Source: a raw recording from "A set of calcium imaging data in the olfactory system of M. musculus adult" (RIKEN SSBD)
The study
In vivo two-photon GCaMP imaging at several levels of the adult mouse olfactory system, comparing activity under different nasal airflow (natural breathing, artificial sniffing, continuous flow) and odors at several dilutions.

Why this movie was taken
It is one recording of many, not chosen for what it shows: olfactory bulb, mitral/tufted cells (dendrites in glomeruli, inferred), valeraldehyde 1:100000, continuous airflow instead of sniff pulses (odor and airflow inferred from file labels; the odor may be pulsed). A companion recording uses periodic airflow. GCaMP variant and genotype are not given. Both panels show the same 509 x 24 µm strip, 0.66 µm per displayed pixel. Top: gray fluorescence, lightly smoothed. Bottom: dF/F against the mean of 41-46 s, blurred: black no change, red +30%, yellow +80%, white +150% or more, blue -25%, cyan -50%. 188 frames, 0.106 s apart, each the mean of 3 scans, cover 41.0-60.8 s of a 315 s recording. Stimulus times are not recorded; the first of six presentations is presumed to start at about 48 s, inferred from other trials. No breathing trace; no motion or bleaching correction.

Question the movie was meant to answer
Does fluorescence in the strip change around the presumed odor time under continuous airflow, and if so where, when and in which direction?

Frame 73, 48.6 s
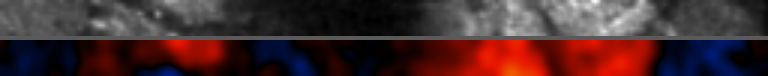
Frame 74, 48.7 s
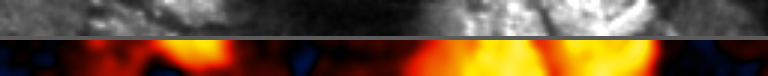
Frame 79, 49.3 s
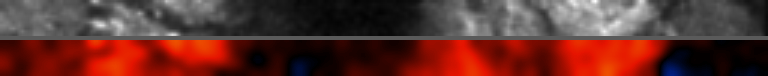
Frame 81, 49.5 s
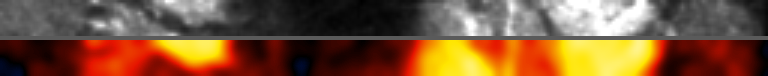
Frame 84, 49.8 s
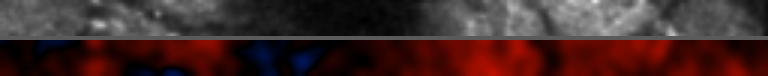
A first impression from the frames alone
Two shared calcium bursts about 0.6 s apart, with no third, under nominally continuous airflow. Seen: four domains, with tufts more than 250 µm apart, rise together at 48.6 s, peak at 48.8-48.9 s, largely fall, peak again near 49.5 s and clear by 49.9 s. No third burst follows and no shared rhythm is evident before. Known: sniffing normally paces the bulb, so steady flow might be expected to give a sustained or smoothly adapting response. Inference: the doublet could come from pulsed delivery or a flow fluctuation that appears only during odor, or from an odor-triggered network cycle (external tufted cell bursting cut off by periglomerular GABA) that stops after two cycles. The companion recording's similar spacing favours a shared delivery feature, or a circuit time constant that happens to match the sniff period.

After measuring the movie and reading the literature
Paired odor bursts under steady airflow: probably pulsed odor
In one odor presentation with nominally steady air through the nose, four patches of a mouse's smell centre flashed twice about 0.6 seconds apart, much as they do with artificial sniffs, most likely because the odor itself came in two pulses rather than because the brain made a rhythm.

Untested first: no valve, airflow or odor-detector trace exists here, and only one of six presentations under continuous airflow can be seen. The cause is therefore inferred.

What is seen. At the presumed odor time, mitral/tufted dendrites in 4 of 4 named domains brighten twice. First bursts centre within about 12 ms of one another near 48.88 s. Second bursts follow after 0.605-0.618 s in 3 of 4 domains and 0.695 s in the fourth. Signals regain baseline by 49.9 s, undershoot, and no domain then exceeds +17% after 50.5 s. The doublet meets a peak-and-dip criterion in 25 of 48 columns of the strip, with either display scaling. Motion, repeated frames and clipping do not explain it, and averaging three scans cannot plausibly make it.

The companion movie with artificial sniffs shows the same doublet in 4 of 4 domains. Sniffing there continues at 0.598 s, but large bursts stop after two. Shifted by 0.25-0.30 s, its time courses correlate with those under continuous airflow at 0.96-0.98. It is not a perfect copy: its burst intervals are slightly shorter, and fewer columns meet the dip criterion.

Was the air pulsing? A far-left domain follows each artificial sniff but shows no such component during the continuous doublet. Injecting scaled copies of its sniff response shows that half-size modulation would be found in 138 of 138 windows and 0.3-size in 129, but 0.2-size in only 87. Sniff-sized airflow pulses are unlikely; small ones are not excluded.

What is inferred. The match with the apparatus period in 3 of 4 domains, the same count of two, and the absence of any rhythm outside odor favour odor delivered in two pulses within steady flow, at about 78%. A circuit cycle under a single steady pulse keeps about 8%: it would have to match an arbitrary setting and stop after the same two cycles. The fourth domain's late second burst speaks against purely shared timing, though that burst is also weak with sniffs, so adaptation may suffice. The first reader's delivery reading is favoured, its circuit reading not supported but not excluded.

Literature. The nearest paper opened shows mitral/tufted cells following odor pulses at 2 and 20 Hz with flow kept constant. In rats, continuous odorless airflow induced no slow bulb rhythm. The probable source, Iwata et al. 2017, was seen only as a citation and not read. What remains new is at most one domain's 80 ms delay in one event. A photoionization trace or the valve log would settle the cause.

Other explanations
(a) Airflow fluctuation during odor, or residual sniff pulses: about 9%. Against: no 0.6 s component in the airflow-following domain. For: modulation under about 0.2-0.25 of the sniff response would be missed, steady flow might desensitize that domain, and it shows a slow rise of 0.15-0.19 without two peaks. (b) Odor-triggered circuit cycle under one steady pulse: about 8%. For: Rmid's interval differs from the others and bursts are followed by an undershoot. Against: 3 of 4 domains match a period set by the apparatus; two cycles only, as with sniffing; no rhythm outside odor. The undershoot appears with sniffing too, so it does not discriminate. (c) The animal's own breathing: about 3%; no shared rhythm outside odor. (d) Mislabelled file: about 1%; the airflow rhythm is absent. (e) Motion, averaging or display artefact: under 1%; see tried_and_rejected.

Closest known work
Nearest: PMC9145232 (passages opened): mouse M/T cells follow odor pulses at 2 Hz and 20 Hz with flow held constant by blank valves, and couple more to pulsed than to constant odor in a substantial part of the recorded cells. Same principle if the odor here was pulsed; differs in using electrophysiology and natural breathing. Others, passages opened: PMC3027679: continuous deodorized nasal airflow in anesthetized rats induced no slow field-potential rhythm in 27 trials; agrees with the missing baseline rhythm, but is odorless, in rat, and by electrode. PMC8127944: GCaMP6f signals of M/T dendrites in glomeruli follow plume concentration in awake mice. PMC13330860: sniff-elicited theta in the human bulb organizes odor responses; nearest to the circuit reading, but sniff-initiated, human, field potentials. PMC12506969: cites Iwata et al. for glomerulus-specific airflow-driven oscillation. Left as new: nothing firm; only one domain's 80 ms late second burst, in one event.

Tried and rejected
Shift and repeated-frame check (script stopped on an error, rest rerun as): no motion cause. Clipping at most 4%: can flatten peaks, cannot create a dip. Averaging and display: each frame averages 3 scans and the strip is 24 µm deep; the doublet spans about 12 frames with smooth flanks and stays within sharp domain borders, and 25 of 48 columns show it with or without gamma inversion, so averaging or contrast did not make it; aliasing of a fast rhythm is unlikely by reasoning, not tested on raw 28 Hz scans. Excerpting: showing one of six presentations and 20 of 315 s hides repeatability. Spectral search: no 1.67 Hz rhythm; some peaks near 1 Hz slightly pass a shuffle threshold, differ between regions, and the null ignores autocorrelation, so they are not interpreted. Deconvolution with assumed decay times: two separate drive events, but cannot separate pulsed odor from circuit. Results against my reading: Rmid interval 0.695 s; second/first ratio across 29 columns correlates only 0.61 between movies; the column dip criterion is met by 19 of 48 columns in the periodic movie against 25 here, so the periodic doublet is not a perfect copy; airflow test weak below 0.25; intervals here are slightly longer than the periodic burst intervals, 0.57-0.60 s. Spline intervals of 0.42 and 0.76 s are coarse and were replaced by fits for Rmid; the left neighbour was not refitted. Searches ran out, so absence of a printed circuit account is not established.

